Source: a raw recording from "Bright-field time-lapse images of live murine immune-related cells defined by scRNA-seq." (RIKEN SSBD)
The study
Single live mouse cells were filmed in bright field, then isolated by an automated cell picker and profiled by single-cell RNA sequencing, which gave each cell its type. One set covers three cell lines (T cell, leukemia, hematopoietic progenitor), apparently imaged as a mixture (inferred from the file name); another covers primary blood T and B cells.

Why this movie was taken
It is one of many recordings made to pair a cell's label-free appearance over time with its sequencing-defined type; it was not chosen for any event. This cell was assigned to the T cell line. Greyscale transmitted light, Nikon Ti2-E, 20x objective, one focal plane, no reporter; brightness is optical contrast and depends on focus. 30 frames, 1 min apart, 0 to 29 min. The field is a 32 x 32 µm crop, enlarged 4x (bicubic) to 0.08 µm per pixel, so fine detail is limited by the original 0.32 µm pixels. Contrast is fixed; no frames were dropped or averaged. The crop appears re-centred on the cell in each frame (inferred), so travel across the dish cannot be read. No treatment is recorded; medium, temperature and substrate are unknown.

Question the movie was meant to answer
What do the shape, size, outline and internal texture of this single cell look like over 29 min, and do they change?

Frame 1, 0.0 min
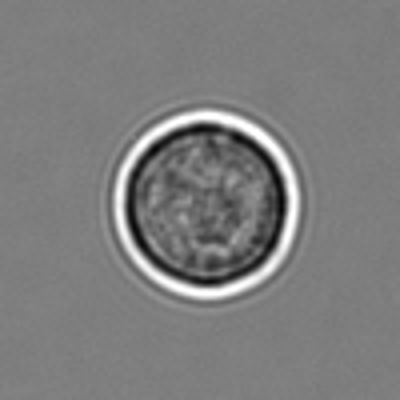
This is a single mouse T-line lymphocyte, an identity that comes from its later RNA profile and not from its appearance. In cells of this kind a large nucleus fills most of the volume, leaving a thin layer of cytoplasm with mitochondria, vesicles and a centrosome. An actomyosin cortex under the membrane sets the shape: even cortical tension rounds a suspended cell, whereas local actin assembly or weakening of the cortex produces ruffles, blebs or a polarised front and uropod. The recording asks how much of this an unstimulated, unlabelled cell shows over half an hour.

At the start the cell is rounded and unpolarised. Its outline is nearly circular, roughly 13 µm across, with no lamellipodium, uropod or bleb, as expected if tension is uniform and adhesion weak. That diameter is larger than a resting blood T cell is known to be and fits a growing, cycling line. The sharp continuous edge and its strong refractive contrast suggest an intact membrane, though they cannot prove viability. The interior is finely mottled, probably organelles overlying nuclear chromatin and nucleoli, but no nuclear boundary can be traced with confidence. A short arc near one side could be part of the nuclear edge or a cluster of organelles. Roundness alone could also mean mitosis, but no metaphase plate is evident.

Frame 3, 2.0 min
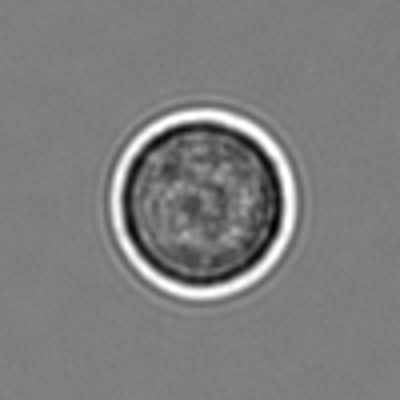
The cortex holds the cell round while its contents shift beneath it. Over two minutes the outline keeps its near-circular shape and its 13.0 µm diameter, with no bleb, ruffle or front, so cortical tension and volume are steady on this timescale. The inside changes, but not completely. From 0 to 1 min about half of the pattern is kept once a small turn of the contents, about 10° anticlockwise in this view, is allowed for. The short arc seen at the start gives way to a small ring-like feature close to where that turn would carry it. By 2 min little of the earlier pattern can be matched, and a darker spot lies near the centre.

The arc is therefore unlikely to be a fixed stretch of nuclear edge, but it need not have been a pure chance alignment either. Mitochondria and vesicles carried by motors and jostled by the active cytoplasm can shift by a micrometre or more in a minute. A weakly attached cell can also pivot or roll, and the small turn makes that a real possibility here. A slight change in focus would alter the fine texture too, and one-minute sampling cannot separate these.

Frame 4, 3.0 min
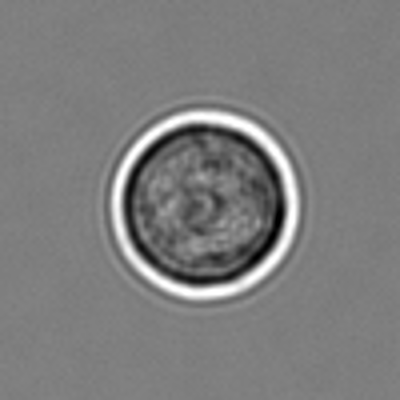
The T-line cell stays round and keeps its diameter, but its contents now turn together. Between 2 and 3 min the dark and bright patches in all four quarters of the cell move round in the same sense, clockwise in this view, by about 55°. A dark patch near the margin is thus carried about 4 µm round the cell, and what looks like patches vanishing and appearing is largely the same set in new places. A weakly attached round cell pivoting on its base, perhaps nudged by the medium or the moving stage, would do this in a minute. Motors moving organelles one by one would not keep their spacing.

The turn reaches from about 2 µm off centre to close beneath the rim, which favours a turn of the whole cell over a rotating nucleus alone, although the smooth cortex carries no landmark to prove it. Only the innermost contents do not clearly follow. There a dark area remains, now bordered by a curved brighter band, so some tilt out of the plane or local rearrangement probably accompanies the turn. The outline shows no bleb, ruffle or leading edge. The dark rim is a little heavier along one flank, as a slight tilt or off-centre optics could produce.

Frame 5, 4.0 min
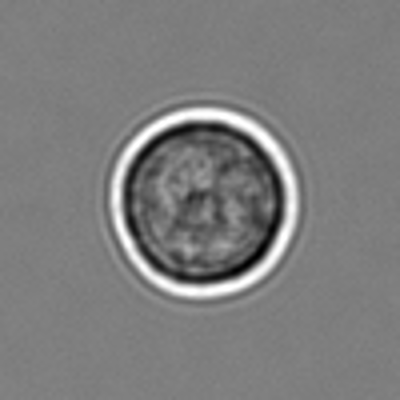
The T-line cell remains round and unpolarised, and the turn of its contents continues more slowly. Between 3 and 4 min the pattern alone matches only weakly, best with a further turn of about 15° in the same sense. Comparing 4 min with 2 min is clearer: most of the interior, from near the centre to the margin, fits a total turn of about 70°. The organelles therefore keep much of their arrangement while the cell, or its contents, pivots, and the view at 3 min may differ partly because of tilt or focus. The diameter is steady and no bleb or ruffle breaks the outline, so the cortex is still balancing internal pressure evenly.

The heavier rim stays along much the same flank while the contents move on, which favours a lasting tilt or slightly off-centre optics over a patch of different cortex carried round with the cell. No protrusion grows there. Near the centre, the curved brighter band is gone, so it was probably not a stable nuclear fold. Darker material still occupies that region, now as a short bar with fainter extensions, which leaves room for a slower nuclear structure seen through other organelles.

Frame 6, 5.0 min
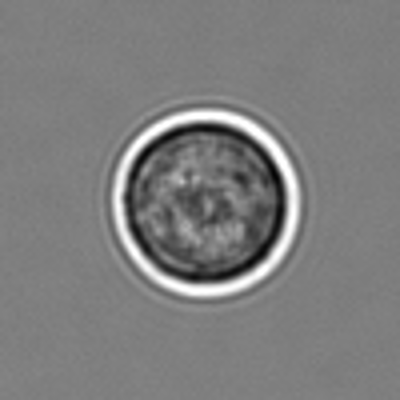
The cortex keeps this T-line cell round for another minute, with no change in diameter beyond frame-to-frame variation, while the view of its contents changes almost completely. The heaviest stretch of dark rim softens and spreads to the neighbouring stretch, and the flatter contour is less obvious. This favours a passing tilt or an optical effect over a lasting local difference in cortical tension, although a brief cortical relaxation cannot be excluded.

Inside, the central bar has given way to a broader, softer dark area in two lobes around a small brighter spot. Darkness has now stayed in this region for several minutes while its shape keeps changing. One peripheral dark patch stays roughly in place while another on the opposite margin disappears, but neither a fixed layout nor any in-plane turn recovers more than a weak match for this minute. That much loss, with a rim that changes little, is more easily explained by the cell tipping out of the plane, so that other organelles come into view, than by organelles moving one by one. A further turn of 20 to 25° may be part of it but is not established, and refocusing may contribute. Nothing here identifies a nucleolus.

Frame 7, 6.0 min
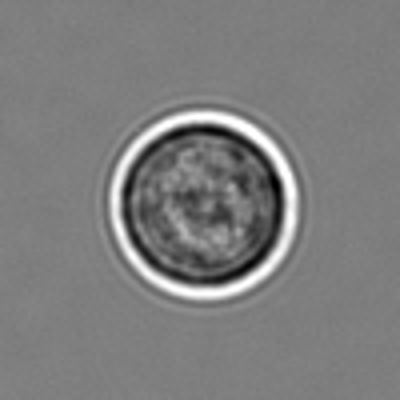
The T-line cell stays round and unpolarised, and for the first time most of its central pattern holds still over a minute. The two dark lobes around a brighter central spot are still recognisable, with the brighter band along one side of them, while the material around them rearranges more. Bright grains near the lobes have faded, and a dark patch has appeared at one margin. The patch that held its place at 5 min remains, somewhat reshaped.

A stable centre with a changing periphery fits slow nuclear contents, such as chromatin or nucleoli, surrounded by faster mitochondria and vesicles. It also argues against a large turn, roll or focus change during this minute. A round cell acts as a lens and can darken its own centre, but that alone would not explain the lopsided lobes. Two matching frames are still too few to call this a nuclear structure. The cortex shows no bleb or ruffle, and the diameter is unchanged.

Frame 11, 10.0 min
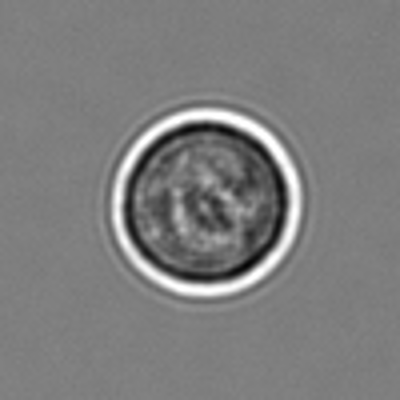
The T-line cell keeps a lasting central pattern, and between 7 and 8 min its contents turn together by about 14°, clockwise in this view. Over these four minutes the dark middle stays inside a brighter, incomplete border. It reads as scattered patches around a bright spot at 7 and 8 min, as a tilted oval about 4 µm long at 9 min, and as a more broken version at 10 min. The centre and the peripheral patches take part in the turn alike, so some of the change between 7 and 8 min is the same arrangement seen at a new angle. From 8 to 10 min there is no further turn, and most of the periphery also holds its layout while single patches change. This strengthens the case for slow central contents beneath more mobile mitochondria and vesicles, with the cell pivoting in steps and not rolling continuously.

The dark zone is too small to be the whole nucleus expected in such a cell. It could include a nucleolus or dense chromatin, or cytoplasm in a nuclear indentation. I gave lensing too little weight at 6 min: the bright spot keeps returning near the cell's centre, as focusing by a round cell could produce, though the changing oval suggests real contents contribute. No clear metaphase plate appears. The outline stays round and its diameter steady, so the cortex shows no sign of polarising.

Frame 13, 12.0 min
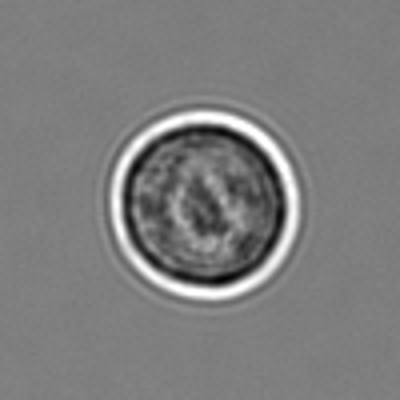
The T-line cell's central contents now form a more coherent pattern, while its cortex stays round and its diameter steady. The broken dark patches at 10 min join around a small bright arc at 11 min. By 12 min they form a tilted oval, roughly 5 by 2.5 µm, between brighter flanks. The central bright spot fades to a faint streak without any matching change in outline, so simple lensing explains less of this pattern than I suggested at 10 min.

One peripheral patch holds its place through all three frames, though reshaped, while smaller grains rearrange on the opposite side. Some cytoplasmic structures are therefore slower than others, and a large roll is unlikely. Dense chromatin, a nucleolus or a nuclear fold could make the oval. A metaphase plate seen edge-on deserves reconsideration in so round a cell, but the soft, changing edges are not diagnostic. Nothing has separated or elongated toward division, and a small focus shift could still sharpen the oval.

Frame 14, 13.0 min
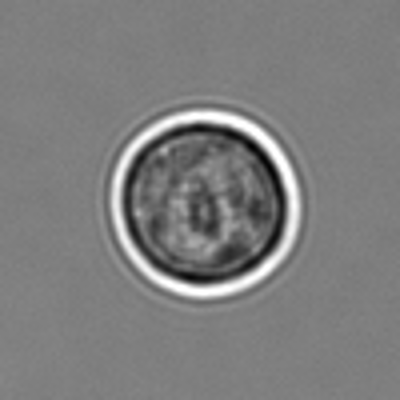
The T-line cell's contents turn together by about 20° this minute, clockwise in this view, and the central structure turns with them. The tilted oval comes upright because of that turn, and it also becomes narrower above while a brighter gap reopens between two dark strips only about 1.3 µm apart. Once the turn is allowed for, most of the central pattern is kept, so the oval is a lasting arrangement of real contents that changes slowly. A chromosome pair separating in early anaphase could look like this, but the strips still merge and a bright spot has come and gone here before. Slow nuclear material, or a nuclear fold seen beneath moving cytoplasm, remains more probable.

The long-lasting peripheral patch slides along the margin in the same sense and by about the same angle, broadening as it goes, so its movement needs no separate transport along the cortex. Patches on most of the margin follow, with one weakly patterned quarter unclear. Centre and margin moving together fit a pivot of the whole weakly attached cell better than organelles moving independently; what drives it is not shown. The cortex stays nearly round, without a bleb or elongation.

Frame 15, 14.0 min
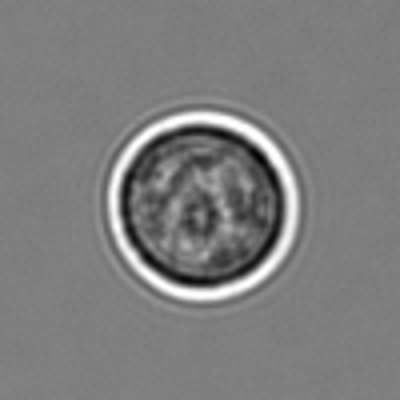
The T-line cell's central dark structure opens into a small, broken ring instead of dividing into two parts, which weakens the early-anaphase reading I allowed at 13 min. The two strips bow slightly apart around a brighter middle but still join at their ends, and the whole feature is only about 3 µm across. Chromosomes pulled by a spindle would be expected to separate clearly within a minute or so and the cell to start elongating, and neither occurs. Slow nuclear material or a nuclear fold, partly masked by moving organelles, remains the likelier source.

Around it, a dark arch has appeared on one side, about 6 µm wide, with brighter material inside. Mitochondria and vesicles gathered along the nucleus could produce this, but one frame cannot establish a nuclear border. The long-lasting peripheral patch slides a little further along the margin and breaks up, which fits organelle movement, a slight roll or refocusing. The cortex stays round, with diameter unchanged.

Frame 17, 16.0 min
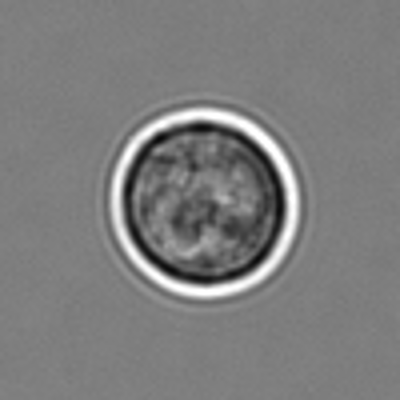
The T-line cell reshapes its central pattern without dividing, and then its contents turn together by about 18°, clockwise in this view, between 15 and 16 min. The small ring fills into a soft tilted oval under a bright arc at 15 min. By 16 min it reads as an irregular dark area about 4 µm across, but much of that change is the turn: with the angle allowed for, most of the central pattern is kept. No paired masses separate and the cell does not elongate, so anaphase is now very unlikely. The arch I took at 14 min as possible organelles along the nucleus is gone within a minute, so it was not a stable nuclear border.

Patches in all four quarters of the periphery follow the same turn, moving about 1 to 1.7 µm round the cell, and the centre turns by a similar or slightly larger angle. Mitochondria and vesicles shuttled one by one would not keep step like this. A weakly attached cell pivoting on its base is the simplest explanation, with smaller organelle movements added to it. The cortex keeps diameter steady; a slight flattening of one stretch of contour is too small to call a protrusion or polarisation.

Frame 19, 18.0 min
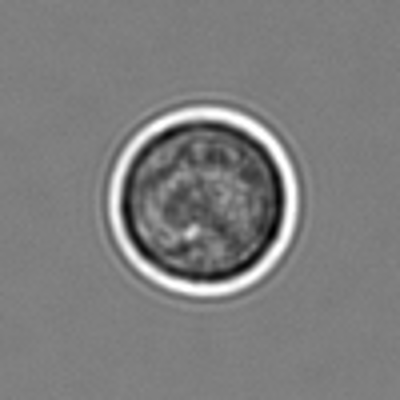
The T-line cell keeps its cortex round and its diameter steady while its contents turn again, by about 22° between 17 and 18 min and in the same sense as before. The central dark area becomes a broken patch with a darker spot at 17 min. By 18 min it is softer and lies a micrometre or two off centre, trailing a faint band toward the opposite flank. A fixed optical effect of the cell's curvature would stay central, so the shift again favours real contents.

A compact bright grain, about 1 µm long, stands out beside the dark area at 18 min. A fainter spot at 17 min lies where the turn would bring it to this place, so it may be a lipid droplet or vesicle coming into better focus, although a chance overlap of smaller bodies is not excluded. Dark patches along one side now form a broken arch with brighter material inside, recalling 14 min, which makes organelles gathering around the nucleus somewhat more plausible, though no nuclear envelope is resolved. Patches in all quarters of the periphery take part in the turn, and the centre follows too, so a pivot of the whole cell now explains these shifts better than local transport alone.

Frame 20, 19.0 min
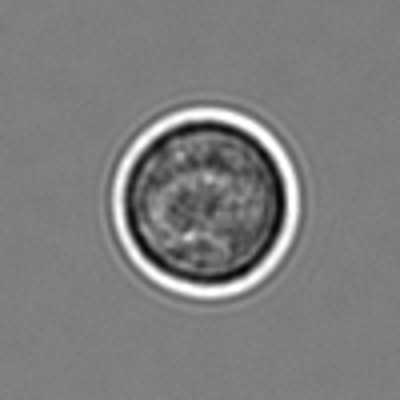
The T-line cell keeps more of its internal layout than usual this minute, so some of its organelle arrangement lasts beyond one frame. The broken arch of dark patches remains along the same side and looks more continuous, with brighter material still beneath it. This strengthens the idea of mitochondria and vesicles gathered around the nucleus, although no envelope is resolved. The compact grain also persists, smaller and dimmer, so it is probably a real body such as a lipid droplet or vesicle, not the chance overlap I allowed at 18 min. A second bright spot appears under the arch.

The central dark area breaks into separate patches, and its faint band fades. Relative to the outline, the grain and parts of the arch shift about half a micrometre the same way, although they lie on opposite sides of the cell. In-plane turning would not do this; a slight out-of-plane roll could. The cortex stays round, with steady diameter and no protrusion.

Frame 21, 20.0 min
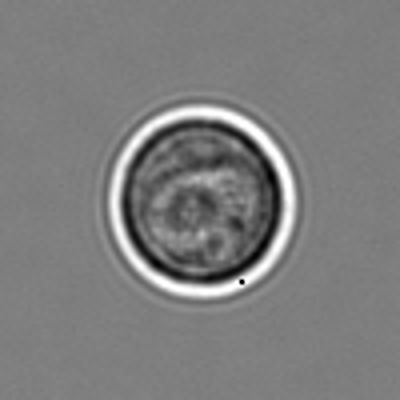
The T-line cell keeps its larger internal layout for a third frame, while much of its contents turns back by about 16°, anticlockwise in this view and opposite to the earlier turns. The arch of dark patches stays on the same side, smoother, with the bright spots beneath it merged into a band. This supports mitochondria and vesicles lying along the nucleus, or the nuclear margin itself, though refocusing could also smooth it. The central patches regroup into a soft ring about 4 µm across around a brighter middle, without separating, and it is not clear that the innermost part shares the turn.

The compact grain dims, and a spot of similar size lies about 1.4 µm farther round at the same distance from the cell's centre, roughly where the turn would carry it. It is therefore probably the same droplet or vesicle. A round dark spot with a brighter border stands out nearby, possibly a vesicle entering focus, along with a separate dark patch on the adjacent flank. A reversal of direction suits a loosely attached cell being nudged or rocking better than a steady internal motor. The cortex holds roundness and diameter; the black dot on the bright edge is probably a single-pixel camera or processing fault, not a particle or bleb.

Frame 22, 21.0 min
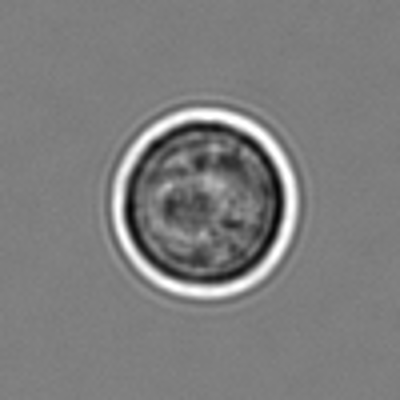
The T-line cell keeps its broad internal plan for another minute, with slower contents near the centre and a crowd of smaller bodies around them, and the contents turn forward again by about 8°. The arch stays on the same side but breaks into a strip and two dark clumps. That fits separate mitochondria or vesicles lined up along the nucleus better than a continuous nuclear margin, though sharper focus could also reveal gaps that were there before. The central ring fills in to a soft dark area with two darker lobes, one of them displaced toward the flank, and nothing separates.

The dark flank patch persists and changes from oblique to nearly level while staying close to its place. The small turn would tilt it the other way, so this is local movement, as of a single elongated organelle or small cluster. The small bright spot beside the centre also remains, which supports a lasting droplet or vesicle. The round dark spot with a bright border is gone, so it was probably a brief overlap or a body leaving focus. The cortex stays round, with steady diameter and no protrusion.

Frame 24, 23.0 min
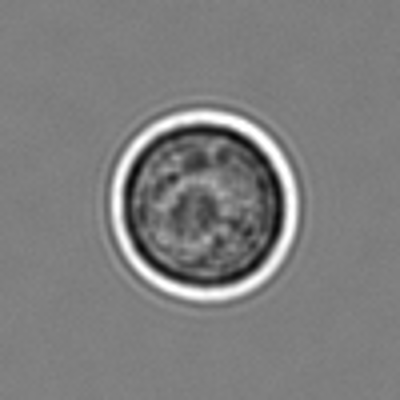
The T-line cell keeps its slower internal layout through these two minutes while the bodies around it regroup. A brighter arc about 6 µm across caps the central dark area in all three frames, separating it from the dark patches nearer the cortex. This layering could be nucleoplasm between a nucleolus or dense chromatin and a shell of mitochondria and vesicles, although no nuclear envelope is resolved. The two dark central lobes merge into a hood at 22 min, then form two broad strips still joined under the arc by 23 min, with no separation suggesting division.

The flank patch broadens, then appears by 23 min as a string of spots about a micrometre across, so it was more likely a cluster than the single organelle I allowed at 21 min. The small bright spot beside the centre holds its place, strengthening the case for a lasting droplet or vesicle. At 22 min a short stretch of contour is flatter by 0.1 to 0.2 µm beside a heavier rim; both are gone by 23 min and are no larger than the outline's usual variation, giving no evidence of sustained polarisation.

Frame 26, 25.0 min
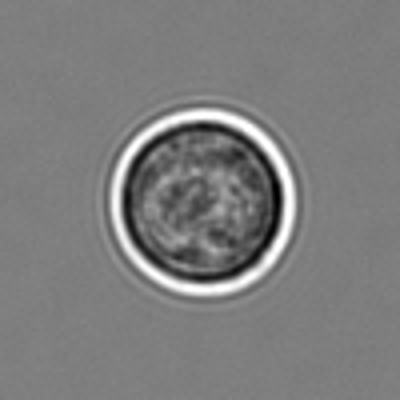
The T-line cell's contents turn together again over these two minutes, by roughly 8° to 24 min and about 18° more by 25 min, clockwise in this view. The flank cluster regroups from separate spots into a compact pair of dark bodies and is carried about 2 µm around the cell between 24 and 25 min. Most patches on the arch side and elsewhere at the margin follow the same sense, one quarter less clearly, and the deeper contents turn somewhat more than those near the rim. A pivot of the whole cell with local organelle movement added fits this better than transport of single organelles. A nucleus turning a little farther than the cytoplasm around it is possible but unproven.

The bright arc breaks up at 24 min and is only fragmentary by 25 min, but with the turn allowed for the centre and its surround still match well, so the layering is blurred more than lost. The central strips become clumps, then a patch and an oblique bar that still adjoin, without division. By 25 min the small bright spot can no longer be followed with confidence. The rim is heavier along the flank where it has often been heavier before, although the contents have turned, so this is probably optical. The cortex stays round, with steady diameter and no protrusion.

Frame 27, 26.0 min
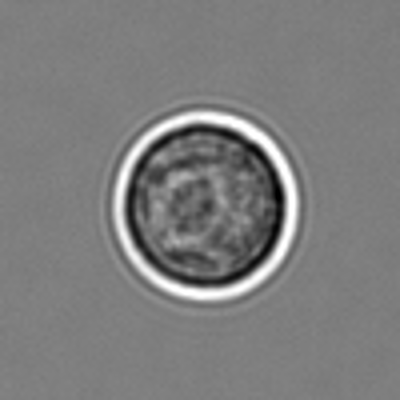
The T-line cell's layered interior becomes clearer again, so its organisation was not lost at 25 min. A dark strip about 6 µm long again spans the arch side, with brighter material beneath it. The central patch and oblique bar give way to a patchy, rounded dark area about 4 µm across. Slow nuclear contents, with mitochondria and vesicles repeatedly regrouping around them, could produce this. A focus shift could also restore the layering, and no nuclear envelope is resolved.

The compact pair of dark bodies fades into a diffuse patch, while the neighbouring marginal patch stays in place relative to the outline and becomes more elongated. The turn of the contents has almost stopped, so this is local organelle movement or bodies leaving focus. The cortex keeps the diameter steady. The rim remains heavier on the same flank and a short stretch of contour flattens by about 0.1 µm, which is within the outline's usual variation; no bleb or front develops.

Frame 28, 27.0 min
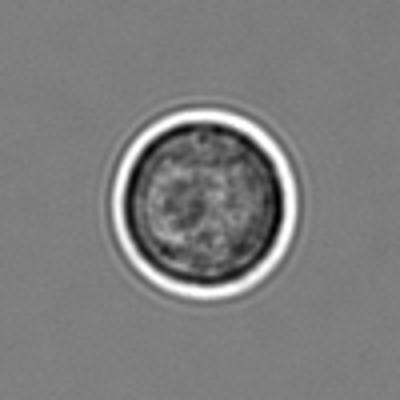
The T-line cell keeps its slow central contents in place while the organelles around them disperse and regroup. The dark central area stays about 4 µm across and slightly off centre. It changes from scattered patches to a lopsided, curved set of lobes, with brighter material still along its outer side. The long strip on the arch side breaks into faint patches, so this layer again looks like bodies that gather and scatter, not a fixed nuclear margin.

The elongated marginal patch loses most of its length, leaving a compact dark body where one end had been, and another dark patch appears on the adjacent margin. The contents turn by only about 8° this minute, in the usual clockwise sense, which is too little to explain these changes. Part of a mitochondrial or vesicle cluster staying put while the rest moves or leaves focus would fit better. A dark spot under 1 µm wide appears against the rim on the arch side, possibly a vesicle near the cortex, but it is a single-frame feature. The cortex stays round, with steady diameter and no protrusion.

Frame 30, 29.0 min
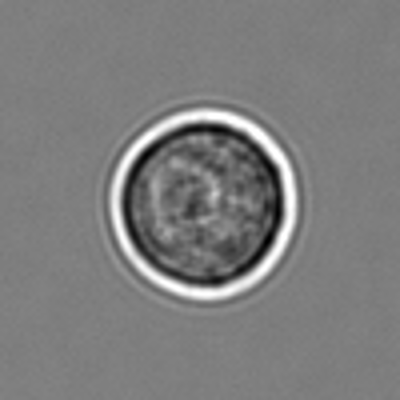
The T-line cell ends the recording round and unpolarised, with its central contents more clearly bordered. Its peripheral contents turn by about 10° to 28 min and then almost stop. The lopsided dark lobes become a ring about 4 µm wide beside a short bright bar at 28 min. By 29 min, bright arcs incompletely surround a patchy dark area of about 5 µm. The bar persists at one edge, so this border is probably real, perhaps material around a nucleolus, dense chromatin or a nuclear fold. A focus shift could also sharpen it, and it is too small to be the whole nuclear envelope.

The spot against the rim at 27 min is gone by 28 min, and the compact marginal body gives way to a diffuse band, so neither proved lasting at this focus. At 29 min about 4 µm of contour looks flatter, ending in a slight corner. The departure from a circle is only 0.1 to 0.2 µm, no more than at several earlier times, so it is not evidence that the cortex is starting to change.

Across 29 minutes, diameter stays near 13.0 µm and nothing divides. The changing texture comes from repeated turns of the contents together, mostly in one direction, with local organelle movement and probably some tipping and refocusing added.

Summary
This rounded T-line lymphocyte probably keeps its shape because a contractile actomyosin cortex balances internal pressure. That process is not labelled, so it is inferred. From 0 to 29 min the cell stays near-circular, 12.9 to 13.2 µm across, with no bleb, ruffle, leading edge or uropod, and it does not divide.

Beneath this quiet outline the contents turn together in steps, mostly clockwise in this view: about 55° from 2 to 3 min, 14° from 7 to 8, 20° from 12 to 13, 18° from 15 to 16, 22° from 17 to 18 and 18° from 24 to 25 min. They turn back by about 16° from 19 to 20 min. In several of these steps the centre and the margin move alike, which suits a weakly attached cell pivoting. Between turns much of the pattern holds from minute to minute (8 to 12 min), with smaller organelle movements added. Before 5 min much less can be matched, perhaps because the cell also tips.

A dark central area persists from 5 min, as an oval (12 min), paired strips (13 min), a small ring (14 min) and an irregular patch (16 min). The strips never separate. From 18 to 23 min an arch of dark patches lies over brighter material; it blurs by 25 min, returns at 26 min and disperses by 27 min.

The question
The cell looks round, smooth-edged and unpolarised, with a diameter of about 13.0 µm and a finely mottled interior. Its shape and size do not change, as 0, 6, 16, 21 and 29 min show. Slight flattenings at 4, 22 and 29 min depart from a circle by only 0.1 to 0.2 µm and none lasts. Its texture does change, through turning and local rearrangement around a persistent dark central area (6, 12, 21 and 29 min).

The movie answers clearly for shape, size and outline. For texture it separates in-plane turning from other change, but one focal plane, coarse detail and one-minute sampling cannot separate organelle movement from tipping or refocusing, and no structure is identified. The quiet outline is not typical of the line: three other T-line cells from the same set, of similar size, ruffle or bulge within the half hour.

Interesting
1. The contents turn as a unit, in steps and once backwards (2 to 3, 12 to 13, 15 to 16, 17 to 18, 19 to 20 min). I am confident of the turning, less of its cause. A loosely held cell pivoting as the medium or stage moves is most likely; a rotating nucleus and cytoplasm inside a still cortex is possible. Surface-bound beads with a nuclear label, imaged every few seconds on a still stage, would separate the two; ATP depletion would test whether the turning is active.

2. The cortex is unusually still for this line. Weak attachment or low protrusive activity would explain it. So might early mitosis, when other cells round up under raised cortical tension and rarely bleb [PMC7423972], but no plate is resolved and nothing separates in 29 min. Confidence is low. A live DNA dye and a viability dye would decide.

3. The dark central area keeps its identity while its form changes, often slightly off centre (18, 21, 29 min), and follows several turns, so real contents contribute with moderate confidence. Another T-line cell that is ruffling, and so probably not in mitosis, shows a similar dark centre with a bright border, which favours a nucleolus, dense chromatin or a nuclear fold over a chromosome plate. The surrounding arch (18 to 27 min) may be mitochondria or vesicles beside the nucleus. DNA, nucleolar and mitochondrial labels with focus stacks would test both.

